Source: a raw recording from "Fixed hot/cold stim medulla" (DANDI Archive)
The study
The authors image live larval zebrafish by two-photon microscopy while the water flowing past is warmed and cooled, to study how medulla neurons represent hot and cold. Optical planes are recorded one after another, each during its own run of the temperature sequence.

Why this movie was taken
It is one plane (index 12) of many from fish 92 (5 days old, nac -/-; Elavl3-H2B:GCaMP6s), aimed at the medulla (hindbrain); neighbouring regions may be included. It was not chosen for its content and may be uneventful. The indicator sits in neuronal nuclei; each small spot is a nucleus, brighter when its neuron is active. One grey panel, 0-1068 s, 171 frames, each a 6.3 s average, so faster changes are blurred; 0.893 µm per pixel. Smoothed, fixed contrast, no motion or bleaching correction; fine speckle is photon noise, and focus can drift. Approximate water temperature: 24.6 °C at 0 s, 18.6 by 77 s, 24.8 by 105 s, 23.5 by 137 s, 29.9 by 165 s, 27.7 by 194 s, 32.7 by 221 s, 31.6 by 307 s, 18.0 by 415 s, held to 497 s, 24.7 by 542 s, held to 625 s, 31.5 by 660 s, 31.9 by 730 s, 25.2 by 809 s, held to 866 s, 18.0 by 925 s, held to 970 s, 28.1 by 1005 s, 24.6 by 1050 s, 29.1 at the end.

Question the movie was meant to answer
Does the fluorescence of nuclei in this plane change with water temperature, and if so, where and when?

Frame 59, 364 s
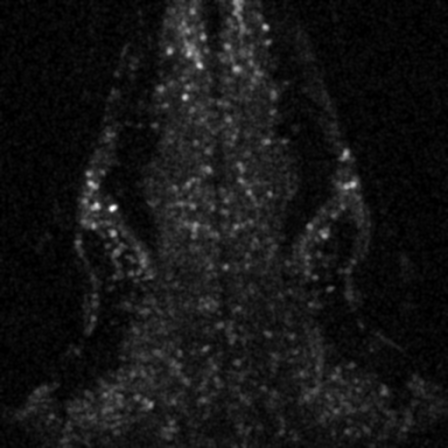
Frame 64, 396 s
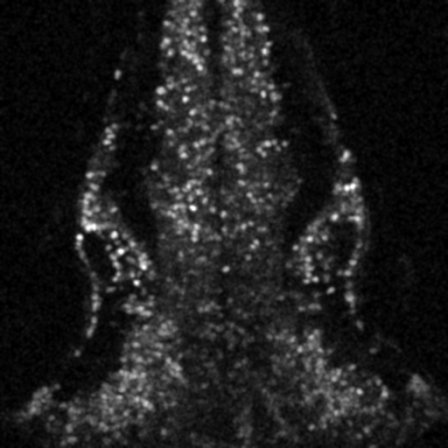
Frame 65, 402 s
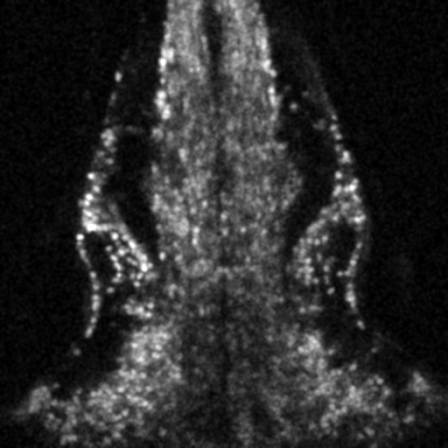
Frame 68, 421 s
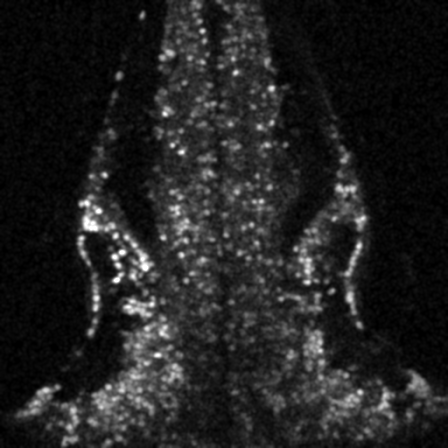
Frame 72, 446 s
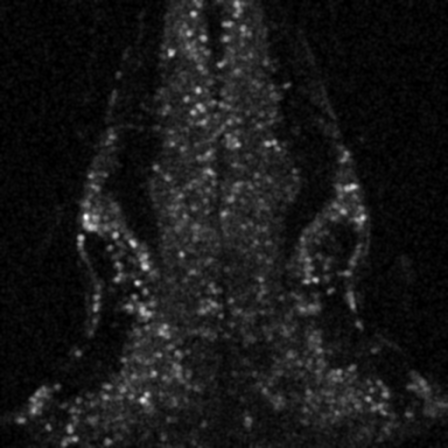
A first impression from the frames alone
The same three corner nuclei seem to run out of phase with the cold-recruited crowd, and return after several separate coolings. Seen: one of the three is intense at 364 s (mid-cooling), cannot be distinguished at 396-427 s when the crowd peaks, and returns. The trio stands out at 484 s late in the cold hold and outlasts nearly everything at 515 s. A matching trio is bright at 823-854 s and again at 967-986 s, but cannot be picked out at 911-924 s. The notes treated these as separate transient events, but the spacing matches each time. Inference: these could be neurons suppressed during the population surge and disinhibited afterwards, or neurons with prolonged after-discharge. Slow calcium clearance alone does not explain a dip followed by a return. Crowding, display saturation or a depth shift during the surge could hide them.

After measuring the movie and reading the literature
Three hindbrain neurons fall silent in deepest cooling
In one young zebrafish, three neurons at the edge of the hindbrain switch on as the water cools, go dark just as most other neurons peak in the cold, and come back together tens of seconds later while the water is still cold; only one clear similar cell was found in a second fish and none in a third.

The test that would settle the cause, silencing inhibition or varying cooling speed with the tail recorded, cannot be run on these data, and the focus test came out ambiguous close to the cells. So the claim is narrow: three neurons, one plane, two long coolings.

When the water around this larva cools, much of the hindbrain brightens in a surge peaking near 18 °C. Three neurons at its lateral edge do otherwise. They light up during moderate cooling, go dark as the surge peaks, and return while the water is still at 18 °C. After local registration, the bright cells before and after each surge lie at the same places within a pixel. The innermost is cleanest: 214, 26 and 191 before, during and after the first surge; 230, 48 and 207 around the second. A fixed test passes two of 677 nuclei, both from the trio; the third fails because its mask takes in a neighbour.

Saturation cannot explain the dips. Crowding affects two of the three. Depth change is less certain. Over the wider corner, nuclei keep their positions from surge to late hold (0.61-0.62, chance 0.04). Close around the trio the match is lower (0.50 and 0.37), and in the first surge hardly better than the match to warm frames (0.43). I give a local depth change about 0.12.

The trio bursts together, and two more nuclei, one near the mirror position, share those bursts even outside the surges (r 0.72 and 0.68). But those two lack the early bright phase, so a bilateral on-off-on group is not shown.

Elsewhere, one corner nucleus of 17 in a second fish passes, and one of 34 in the next plane by a looser test; none passes in a third fish or in plane 3. A weaker pattern, dark in the surge and bright later, is found on both sides in the second fish (5 of 17). The trio may be an extreme of this commoner late-cold type.

Why they fall silent is untested. Temperature alone fails, since they are dark and then bright at 18 °C. Suppression by the surge, then release, fits the timing, but they return at very different crowd levels and also pause once with no surge. Adaptation to the rate of cooling, or a link to movement, remains open. Averaging over 6.3 s could exaggerate synchrony but not create the dips.

The surge itself is known in larvae (PMC8996001). Cells silenced within it were not found in print, though the depositors' own paper, if any, was not available. The cells' anatomical identity is unassigned.

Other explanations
1. Rate-of-cooling or moderate-temperature tuning with slow adaptation, without inhibition by the crowd. FOR: active about 19-27 °C on cooling, silent above 29 °C. AGAINST: dark then bright at constant 18 °C and near-silent at 24.9 °C, so temperature alone fails, though adaptation could rescue it. About 0.25.
2. Movement- or state-linked group, with deep cold stopping movement. FOR: shared bursts with a near-mirror cell. AGAINST: no relation to registration steps (r 0.11) or frame decorrelation (0.05), but image sharpness relates at 0.30 against a null of 0.16, which brighter nuclei could cause. Without tail data, about 0.15.
3. Small local depth change hiding the cells. FOR: close to the trio, first-surge nuclei match warm frames (0.43) nearly as well as late-hold frames (0.50), and the second surge matches the late hold only 0.37; different neighbours appear beside A and B. AGAINST: matches are far above chance (0.03-0.07), activity itself changes which nuclei are visible, wider-corner match is 0.61-0.62, and in-plane shift is similar when C is dark (-1.5) and bright (-1.8). About 0.12.
4. Direct cold effect such as depolarisation block. AGAINST: calcium should rise, but C falls to rest. About 0.05.
5. Crowding or saturation: crowding contributes to A and B; neither explains C.
6. Calcium clearance or after-discharge alone: rejected by the dip and return.

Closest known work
Nearest opened: PMC8996001 (passages read). Gradual cooling of larval zebrafish produces a surge of calcium in pretectum and hindbrain. Same: the crowd's cold surge, so that part is not new. Differs: the passages read describe no cells that go dark during the surge and return. What is left as new is the on-off-on behaviour of three cells.
PMC9946826 (passages read): transient and sustained cool neurons in mouse cortex. Same: rate-like versus level-like cold coding. Differs: mammal; no on-off-on cells in the passages read.
PMC10624821 (passages read): fly second-order neurons give brief responses at onset of heating or cooling. Same: not set by absolute temperature. Differs: insect; onset responses, not silencing at peak cold.
PMC9831669 (abstract only): inhibitory mouse spinal neurons tune cold sensitivity. Differs: mouse, spinal cord.
PMC10770330 (abstract only): disinhibitory circuit for rapid cooling in C. elegans. Differs: species, time scale.
PMC6078793 was tried and unavailable; not used.

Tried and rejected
Against my reading:
- A bilateral on-off-on group: dropped. The near-mirror cell shares bursts but lacks the early phase, and its core rises in the first surge (60 to 75) rather than dips.
- Corner enrichment: my earlier Fisher tests used boxes drawn after seeing the cells. Retested with one disc set from the trio and folded across the midline: share of all discs doing as well 0.035 in plane 13 and 0.027 in fish 91, but 0.159 in the main plane once the trio is left out; no hits in plane 3 or fish 62. The midline for fish 91 was set by eye.
- Local focus: ambiguous near the trio.
- Fixed pocket threshold and temperature alone: rejected.
- Strict on-off-on class: 2 of 677 here, 1 each in plane 13 (not corner), plane 3 and fish 91, 0 in fish 62; tiny counts.
- Late-cold cells are commoner (8 of 677, 8 of 673, 9 of 526, 24 of 281 in both holds), so the trio may be an extreme of that class.
Could not be run: tail movement, blocking inhibition, different cooling speeds, raw frame rate, plane 11 (not offered).
PROCESSING: 6.3 s averaging and 1.3 px smoothing blur onset and merge A and B with neighbours, and averaging can exaggerate synchrony; they cannot make C bright, dark and bright over tens of seconds. This is a full recording, not an excerpt. A single optical plane can lose cells with depth. Plane 17 was uninformative.

